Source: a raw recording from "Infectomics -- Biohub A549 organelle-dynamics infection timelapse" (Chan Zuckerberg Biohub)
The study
Live A549 human lung adenocarcinoma cells with fluorescent reporters are imaged in 3D over time on Mantis, a combined label-free and light-sheet microscope, in three conditions: uninfected, dengue virus (MOI 5) and Zika virus (MOI 5). Each condition has one well of 81 fields with this marker.

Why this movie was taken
It is one of many fields from the uninfected control well (B2), to which neither virus nor vehicle was added, for comparison with the infected wells. It was not chosen for any event. Left: fluorescence, green = CAAX-mScarlet (plasma membrane), magenta = H2B-IFP (nucleus). Right: label-free phase of the same field, one plane. 0.260 µm per pixel; 11 frames, 120 min apart, from 5 h to 25 h after the other wells were infected (taking the archive's 'hours post perturbation' as the first frame). Fluorescence is a projection that may not span the full cell depth, shown with gamma 0.7 and fixed contrast; the brightest parts can saturate. Bleaching, drift and focus are uncorrected. With 2 h gaps, fast events can be missed and cells are hard to follow. Fields may overlap.

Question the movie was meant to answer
How do the shape, arrangement, number and nuclei of uninfected cells behave over these 20 h, if they change at all?

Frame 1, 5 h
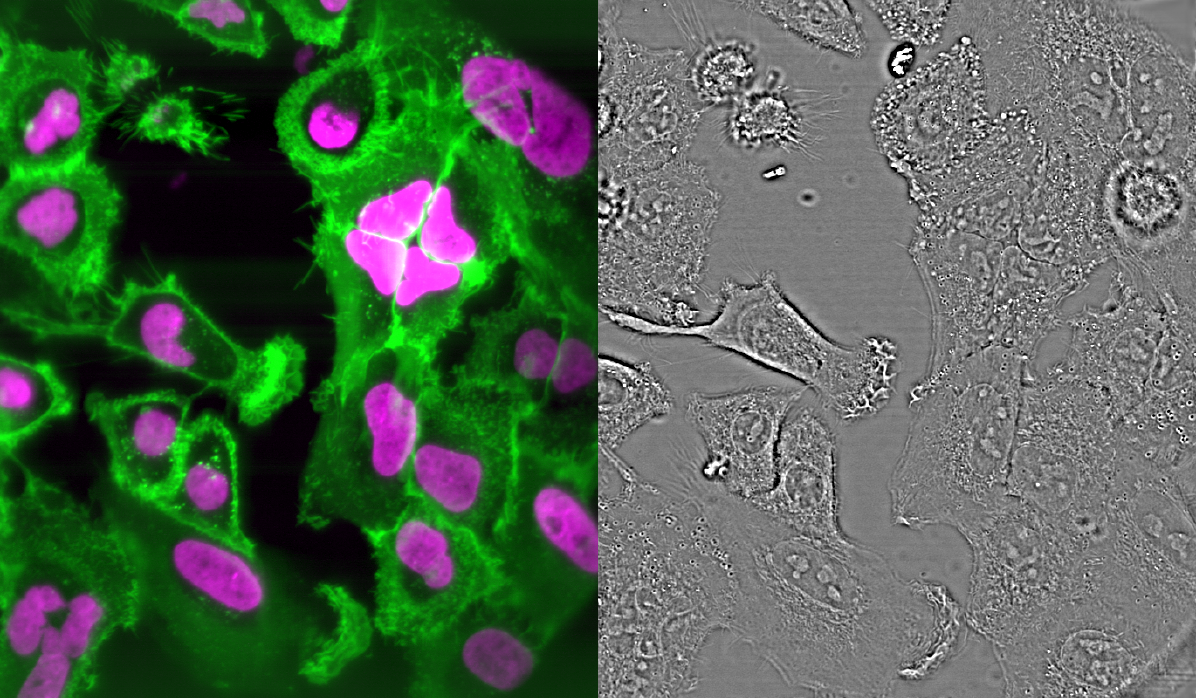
The system is a partly confluent sheet of A549 lung epithelial cells growing without virus, the baseline for judging what dengue and Zika change. CAAX-mScarlet, anchored in the plasma membrane by its lipid tail, outlines edges, ruffles and protrusions, while H2B-IFP marks chromatin and so reports nuclear shape, division and death. Such cells normally spread on the substrate, crawl into free space by actin-driven protrusion, and divide roughly once a day, so 20 h could include about one cycle.

At 5 h the cells are mostly spread and adherent, with interphase nuclei, nucleoli visible in phase, and an open gap they could fill. One cell in the gap is strongly polarised: a broad, membrane-rich ruffled lamellipodium faces the free space and a thin tail trails behind, the form of a migrating cell. Nuclei vary widely in size and shape. Four very H2B-bright, wedge-like nuclear profiles meet along membrane lines; they may be closely packed cells or one multinucleate or lobed cell with membrane folded between the lobes. Near the top of the gap, two adjoining rounded bodies are tethered to the substrate by radiating fibres. Their H2B is faint, perhaps because a tall, rounded cell holds its chromatin outside the projected planes. They could be a cell pair in or just after division, or poorly attached or dying cells. I see no clear mitotic figure.

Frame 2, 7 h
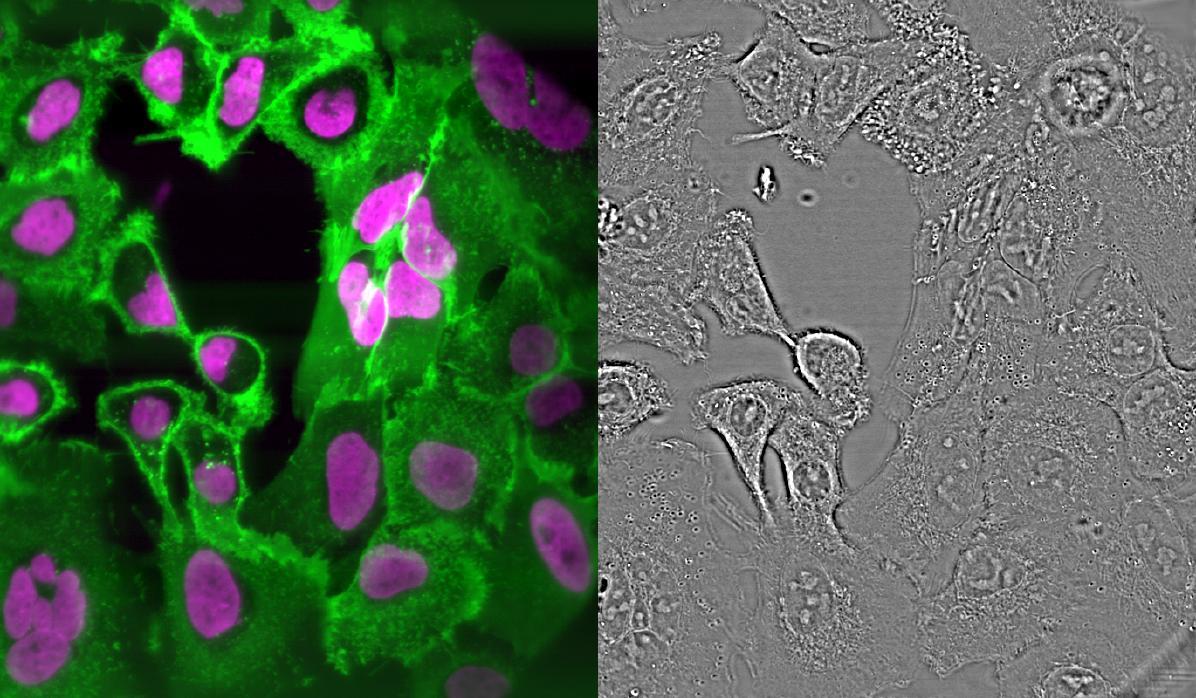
The sheet is closing its gap by spreading and crawling, and it has probably gained cells by division. The cell-free area has fallen by about a third, and the lower part of the gap is now covered by cells extending broad lamellae from both sides.

The polarised cell has been replaced by two smaller cells with compact nuclei, joined by a thin membrane bridge. Their nuclei lie toward the bridge and their ruffles point away from each other, and together they occupy the footprint of the one cell. They are probably daughters crawling apart after a division that fell between frames. A neighbour moving in is not excluded, because the two nuclei together carry more H2B signal than the single cell showed, which a simple split would give only if part of the parent nucleus lay outside the projected planes.

Where the two rounded bodies stood, two spread, healthy cells with clear nuclei now sit side by side. They were probably re-spreading sisters, their H2B faint before because the nuclei sat outside the projected planes.

The four bright nuclei have moved apart and show looser chromatin texture. Their lower H2B brightness says little about their shape, since nuclei across the sheet dimmed over the same interval. Membrane still separates several of them, favouring more than one cell, and one profile now looks folded or bilobed.

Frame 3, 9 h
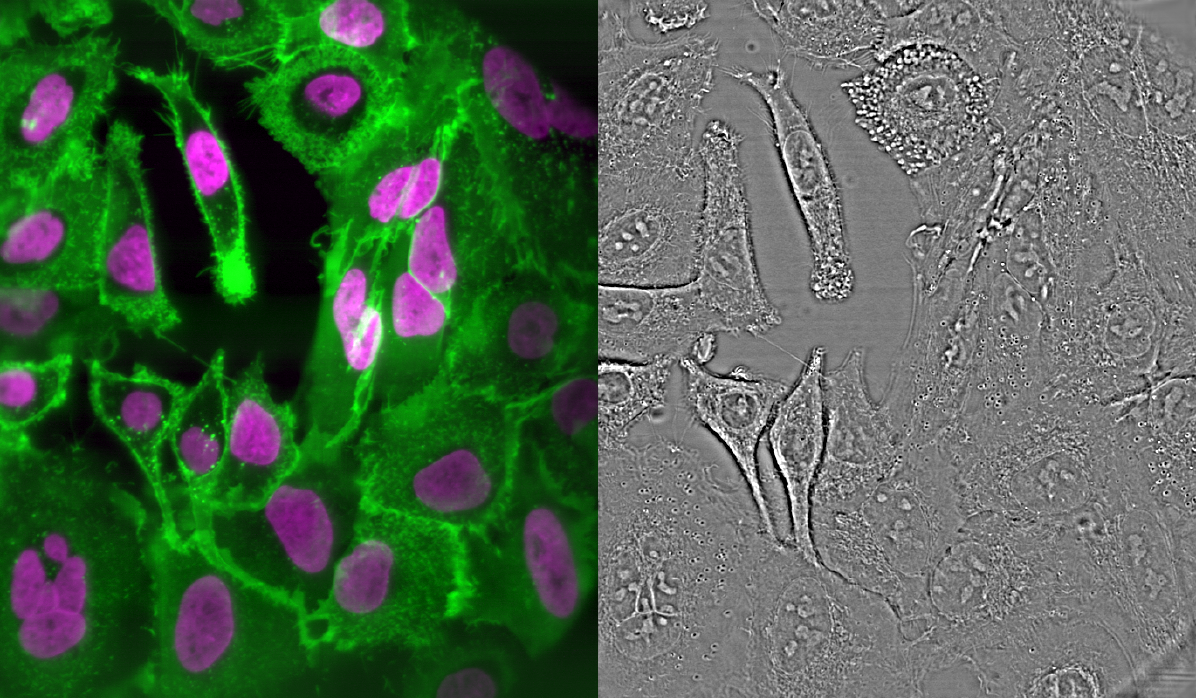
The sheet is closing its gap more slowly and rearranging as it does so. One cell from the pair at the top of the gap has probably detached from its neighbour and crawled into the free space as a long spindle. Its membrane-rich, ruffled end points into the gap, probably the front, and fine retraction-like fibres trail at the other end. The edge it left has opened up locally, but the total cell-free area still fell by roughly a quarter, partly because the spindle now lies in it.

The two presumed daughters have separated. One has elongated along the gap; the other has probably flattened into the lower sheet. Both nuclei look larger and flatter, as expected in early G1 as cells respread. A fine thread still runs from the first toward the lower cells, either a bridge remnant or a retraction fibre.

The bright nuclei have spread further apart, with membrane lines between several, again favouring separate cells. The large lower-left cell keeps its lobed or multiple nuclei without breaking up, which suggests an earlier failed division rather than apoptosis.

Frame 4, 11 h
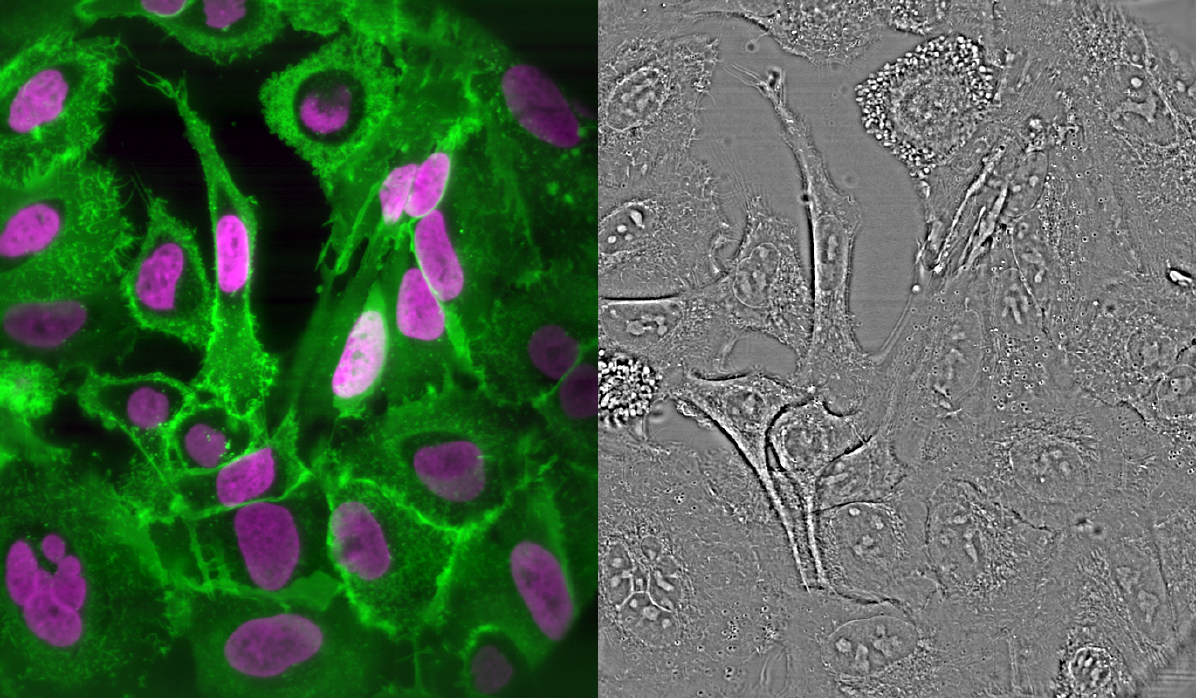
The sheet is closing part of its gap through single-cell migration. The spindle cell has moved its nucleus roughly 25 µm toward the lower cells, and its compact ruffled end has spread into a broad lamella that reaches them, confirming that end as the front. Its rear remains at about the same place, so the body has stretched into a long tail: protrusion and traction are probably outpacing release of rear adhesions. The neighbouring elongated cell shows the opposite step, having withdrawn its long upper process and left fine retraction fibres around a more compact body.

Two adjoining bright nuclear profiles now appear as one smooth nucleus. They were probably two lobes of a folded nucleus that has opened out, which weakens my separate-cells reading for that pair, though one nucleus may have left the projected planes.

At the left edge, where a small cell with a clear nucleus stood at 9 h, a body has rounded up with dense surface projections and no clear H2B. It is probably that cell, its chromatin now above the projected planes, so mitotic rounding and detachment both remain possible. The lobed nucleus stays intact.

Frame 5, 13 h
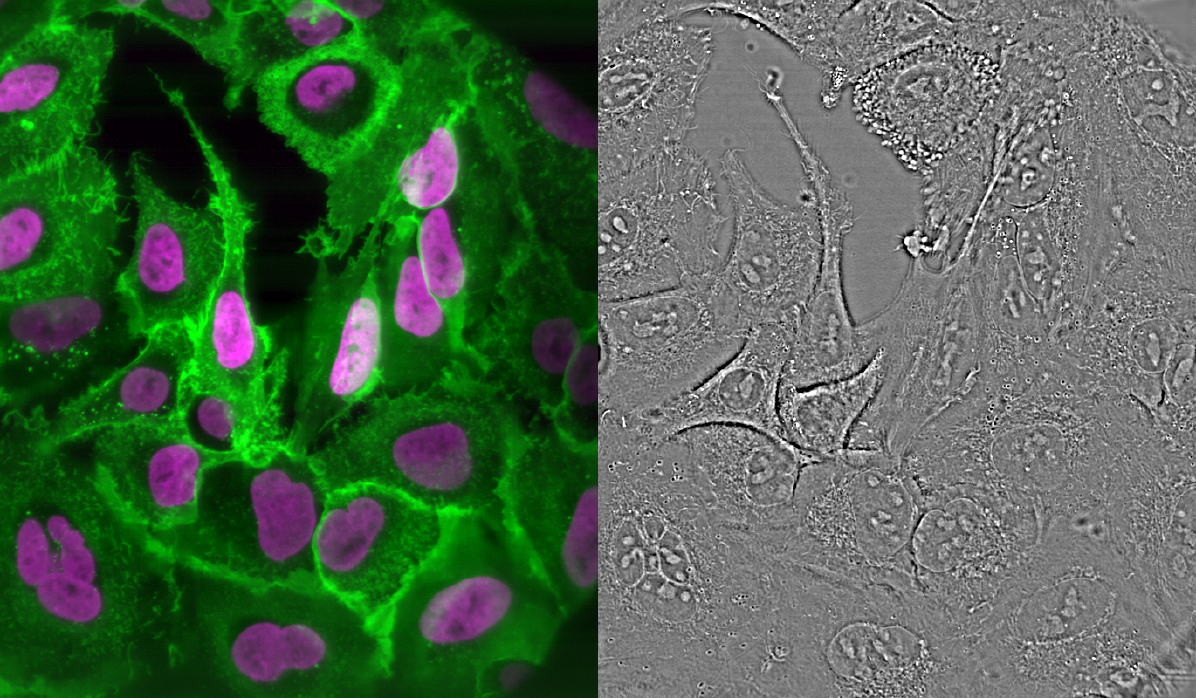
The spindle cell is still pulling itself toward the lower sheet. Its nucleus has advanced by about another 20 µm and become broader, and its lamella now presses around one of the two small cells there. The tail tip has barely moved and the tail has thinned, so rear adhesion probably still holds while the front carries the body forward.

The small cells have lost the long paired processes they extended over their lower neighbours at 11 h. They have retracted into compact, concave-edged shapes, probably pulled taut between remaining attachments. Spreading cells have covered small pockets beside them, but the upper gap stays open.

Another bright pair of nuclear profiles now appears as one nucleus with membrane crossing its edge, again favouring an unfolding lobed nucleus. The large lobed nucleus persists, its lobes rearranged but not fragmenting.

The rounded body at the left edge is gone, with no clear daughter pair in its place. It may have detached, flattened or left the field, so mitosis remains unproven. I see no clear mitotic figure.

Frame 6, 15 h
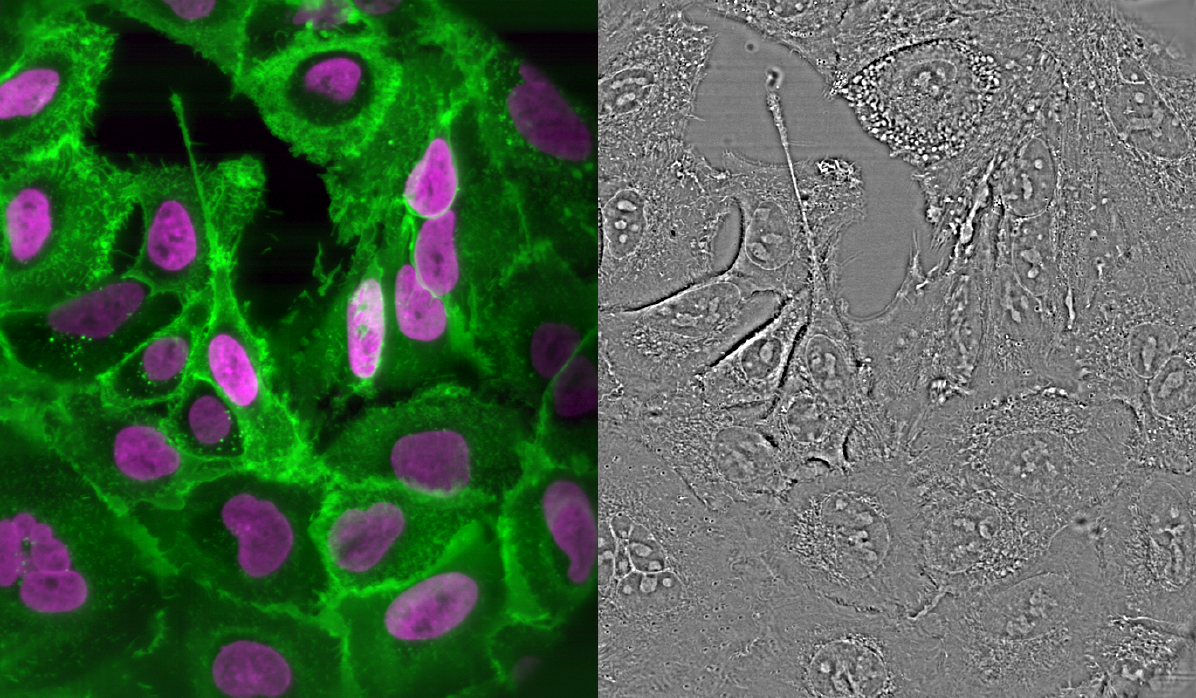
The upper gap is now being filled by a neighbour of the spindle cell. This cell had withdrawn its long process by 11 h, so that retraction was only a pause. It has spread a broad sheet, probably an actin-driven lamella, that crosses the spindle's tail and ends in a thick ruffled front. A slit has opened behind it with fine fibres still spanning it, so its advance probably costs some contact with the neighbour on that side.

The spindle cell has slowed, its nucleus advancing about 10 µm. Its tail is thinner and straighter but its tip has shifted only slightly, so the rear is still probably anchored. Across the gap, the spiky protrusion has gone and membrane strands lie near its former place, consistent with retraction.

A bilobed nucleus in the lower sheet now looks smoothly oval, so some lobing is reversible, though rotation could contribute. The multilobed nucleus remains intact, and I see no clear mitosis.

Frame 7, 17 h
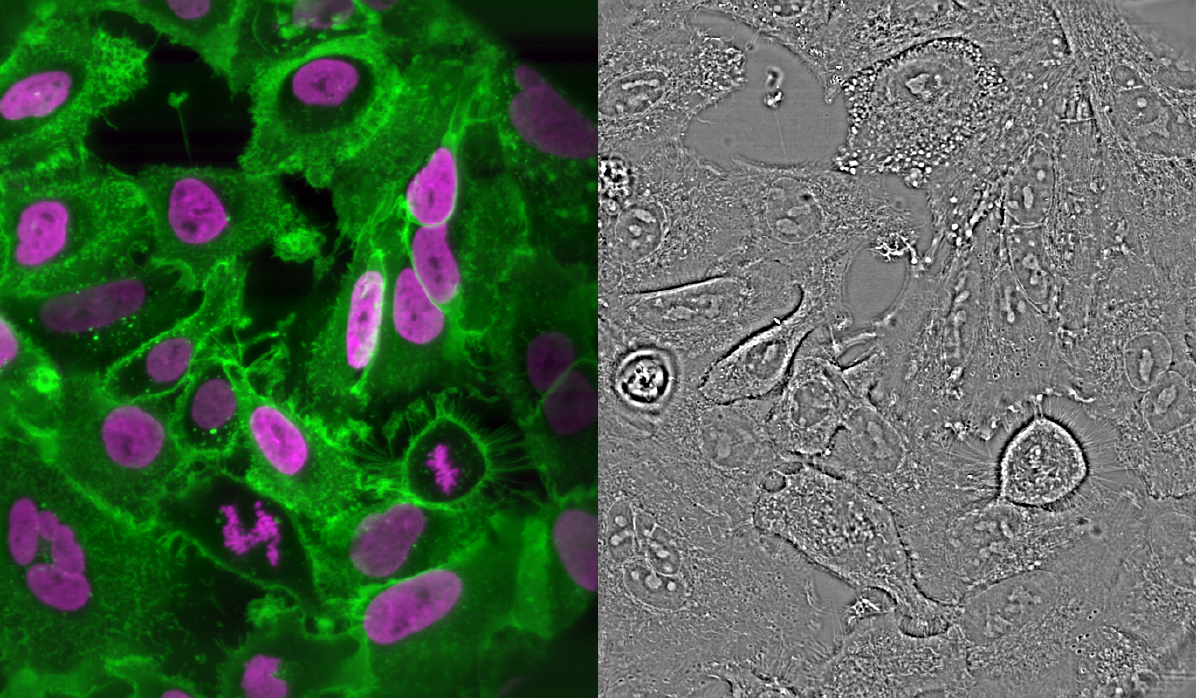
The sheet has entered mitosis: two lower cells whose nuclei were in interphase at 15 h now carry condensed H2B-labelled chromosomes. One has rounded up, with radiating retraction fibres still tying it to its former footprint and chromosomes gathered into a compact bar, so it is in late prometaphase or metaphase. The other is at an earlier stage, probably prometaphase: its chromosomes form an open, irregular arc, and its body has drawn in its margins but remains elongated. A third cell, cut off by the field edge, is probably also in mitosis. Its nucleus, bilobed at 13 h and oval at 15 h, is now a jagged H2B mass about 1.4 times brighter, with no nucleoli or nuclear outline in phase, and its margin has drawn back.

The spindle cell has pulled free of most of its tail. Its nucleus has advanced about 22 µm, twice the previous step, leaving branched fibres behind the body and a beaded membrane thread at the old rear tip. Rear release, probably by tearing, could explain the renewed advance, although the cell moved as far per interval earlier with its tail attached.

The gap-filling neighbour has spread to the opposite side, splitting the gap. The slit behind it has closed, so the contact loss was temporary. The multilobed nucleus has rearranged but remains intact.

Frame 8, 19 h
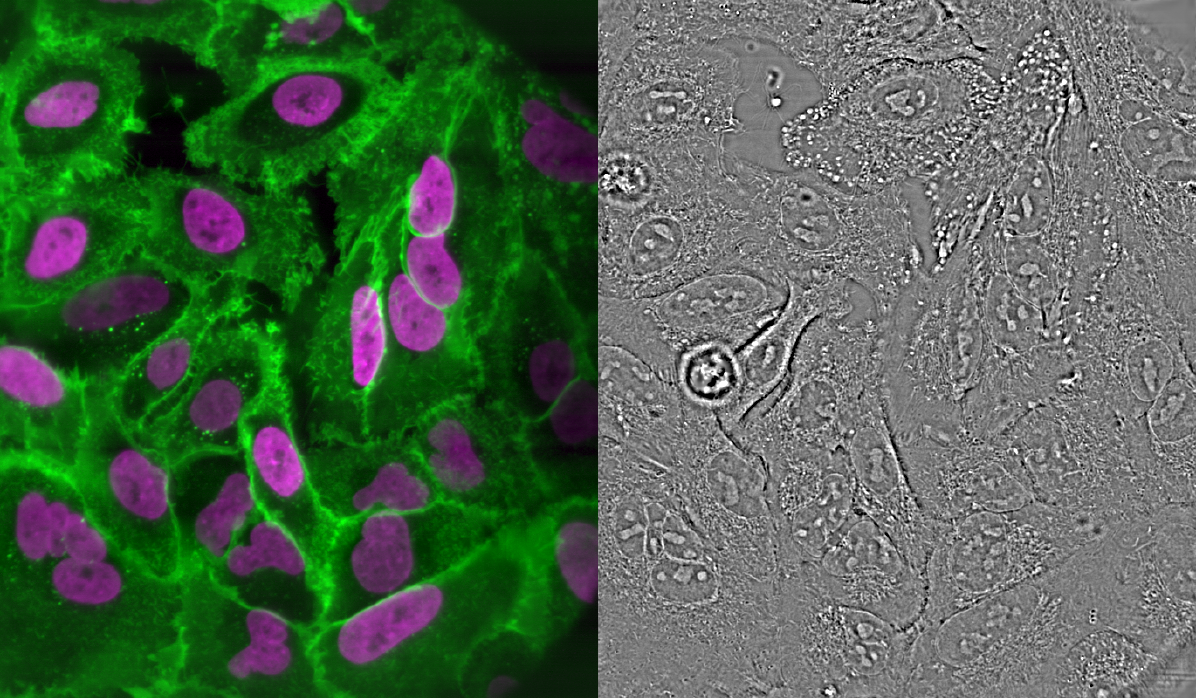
The mitoses have ended in chromosome segregation. The metaphase cell and the earlier-stage cell have each been replaced by a pair of nuclei, about 18 and 14 µm apart, and no condensed figure or rounded mitotic body remains. At the field edge, the jagged mass has given way to one smaller, lobed nucleus with nucleoli, probably a daughter whose sister lies out of view. The new nuclei are small, lobed and dented, as expected shortly after the nuclear envelope re-forms around decondensing chromatin, and nucleoli are visible again in phase. The daughters have already respread, so segregation and reattachment fit within two hours, and the whole of mitosis from interphase nucleus to respread daughters within four. Membrane lies near both complete pairs, but I cannot confirm that cytokinesis is complete in either.

The spindle cell has slowed to about 5 µm and looks narrower, probably because it is now wedged among neighbours. A small cell beside it has spread a ruffled edge over ground where its branched fibres lay. The gap-filling cell has broadened, and the large upper cell has extended toward the opposite side, leaving a small hole and a narrow slit. The multilobed nucleus remains intact.

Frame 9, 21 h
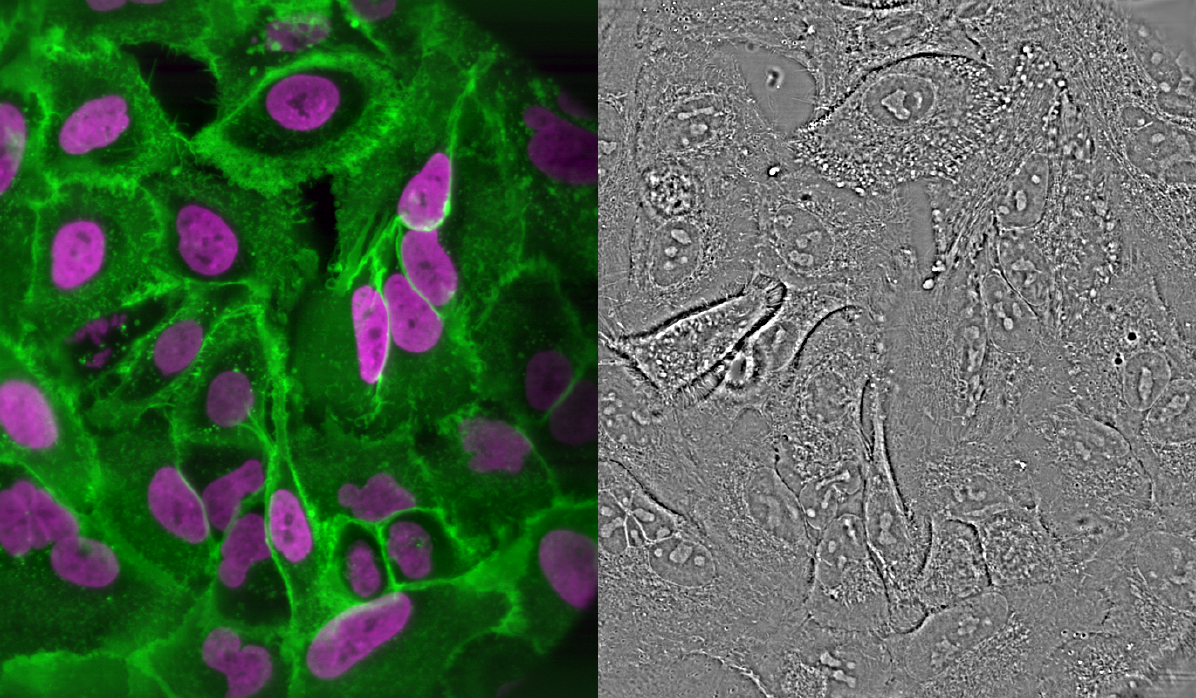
The sheet is still proliferating. A large, unusually H2B-faint interphase nucleus beside the two small cells has been replaced by condensed, scattered H2B clumps. Its cell has drawn into a thick-edged, elongated body that has not rounded, much like the earlier-stage cell at 17 h. This is probably prometaphase, with chromosomes not yet aligned, though nuclear fragmentation in a dying cell is not excluded; the next frame should help decide.

In the lower sheet, one oval nucleus has given way to two smaller nuclei about 14 µm apart, each enclosed in a compact cell with membrane between them. A third fully visible division has therefore probably fallen entirely between frames, with ingression apparently far advanced. One pair formed by 19 h has separated to about 33 µm as its daughters spread.

The spindle cell has advanced about 17 µm and become very slender, so wedging only slowed it briefly. The upper cells now meet across the gap, shrinking the remaining holes.

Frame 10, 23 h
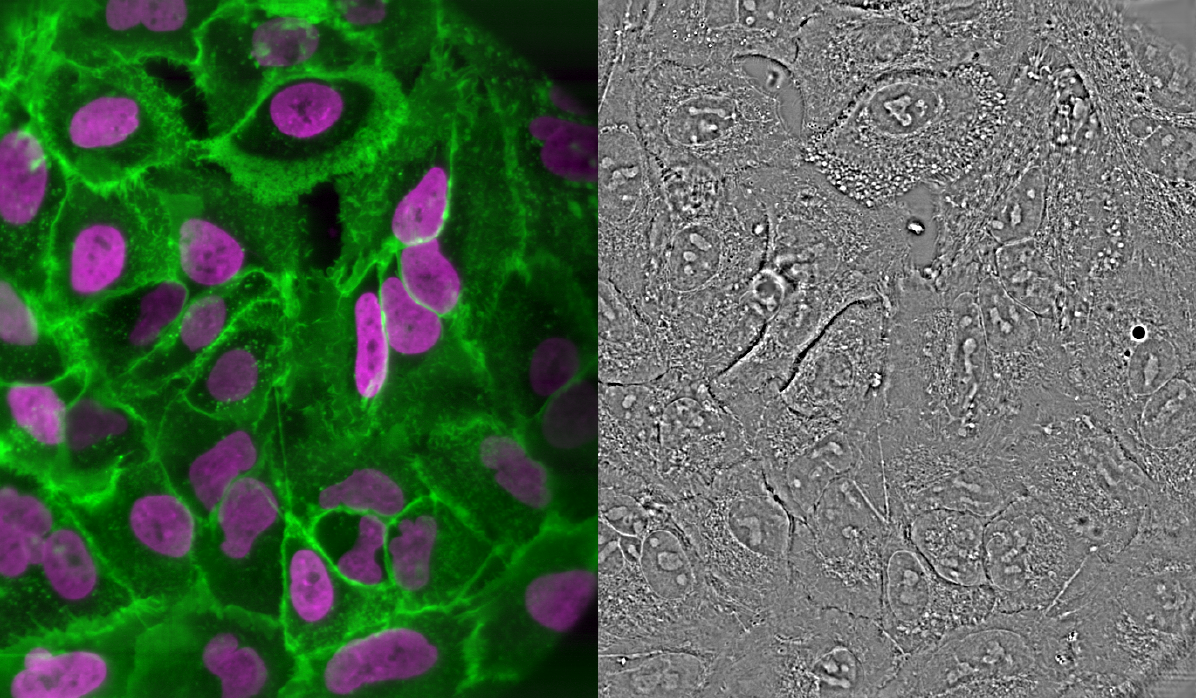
The ambiguous cell from 21 h has most likely completed mitosis, which argues against apoptosis. Its scattered H2B clumps are gone, and two smooth-edged, unusually dim nuclei now lie about 33 µm apart, one near the old site and one farther down the sheet. Their similar faint H2B matches the equally faint parent nucleus of 19 h and suggests sisters, although an incoming neighbour cannot be excluded. A ruffled lamella beside the lower nucleus fits post-mitotic respreading, though the brighter adjacent cell could own it.

The pair first seen at 21 h remains about 13 µm apart with membrane between. One nucleus has become bent and pressed against the side of its rounded cell, so nuclear lobing can appear soon after an apparently normal division.

The spindle cell has pulled in most of its remaining tail, leaving a taut, fine thread behind a shorter, triangular body. Its nucleus moved about 17 µm, partly along with cells below it. The upper hole has narrowed, but the slit persists. The multilobed nucleus has not fragmented.

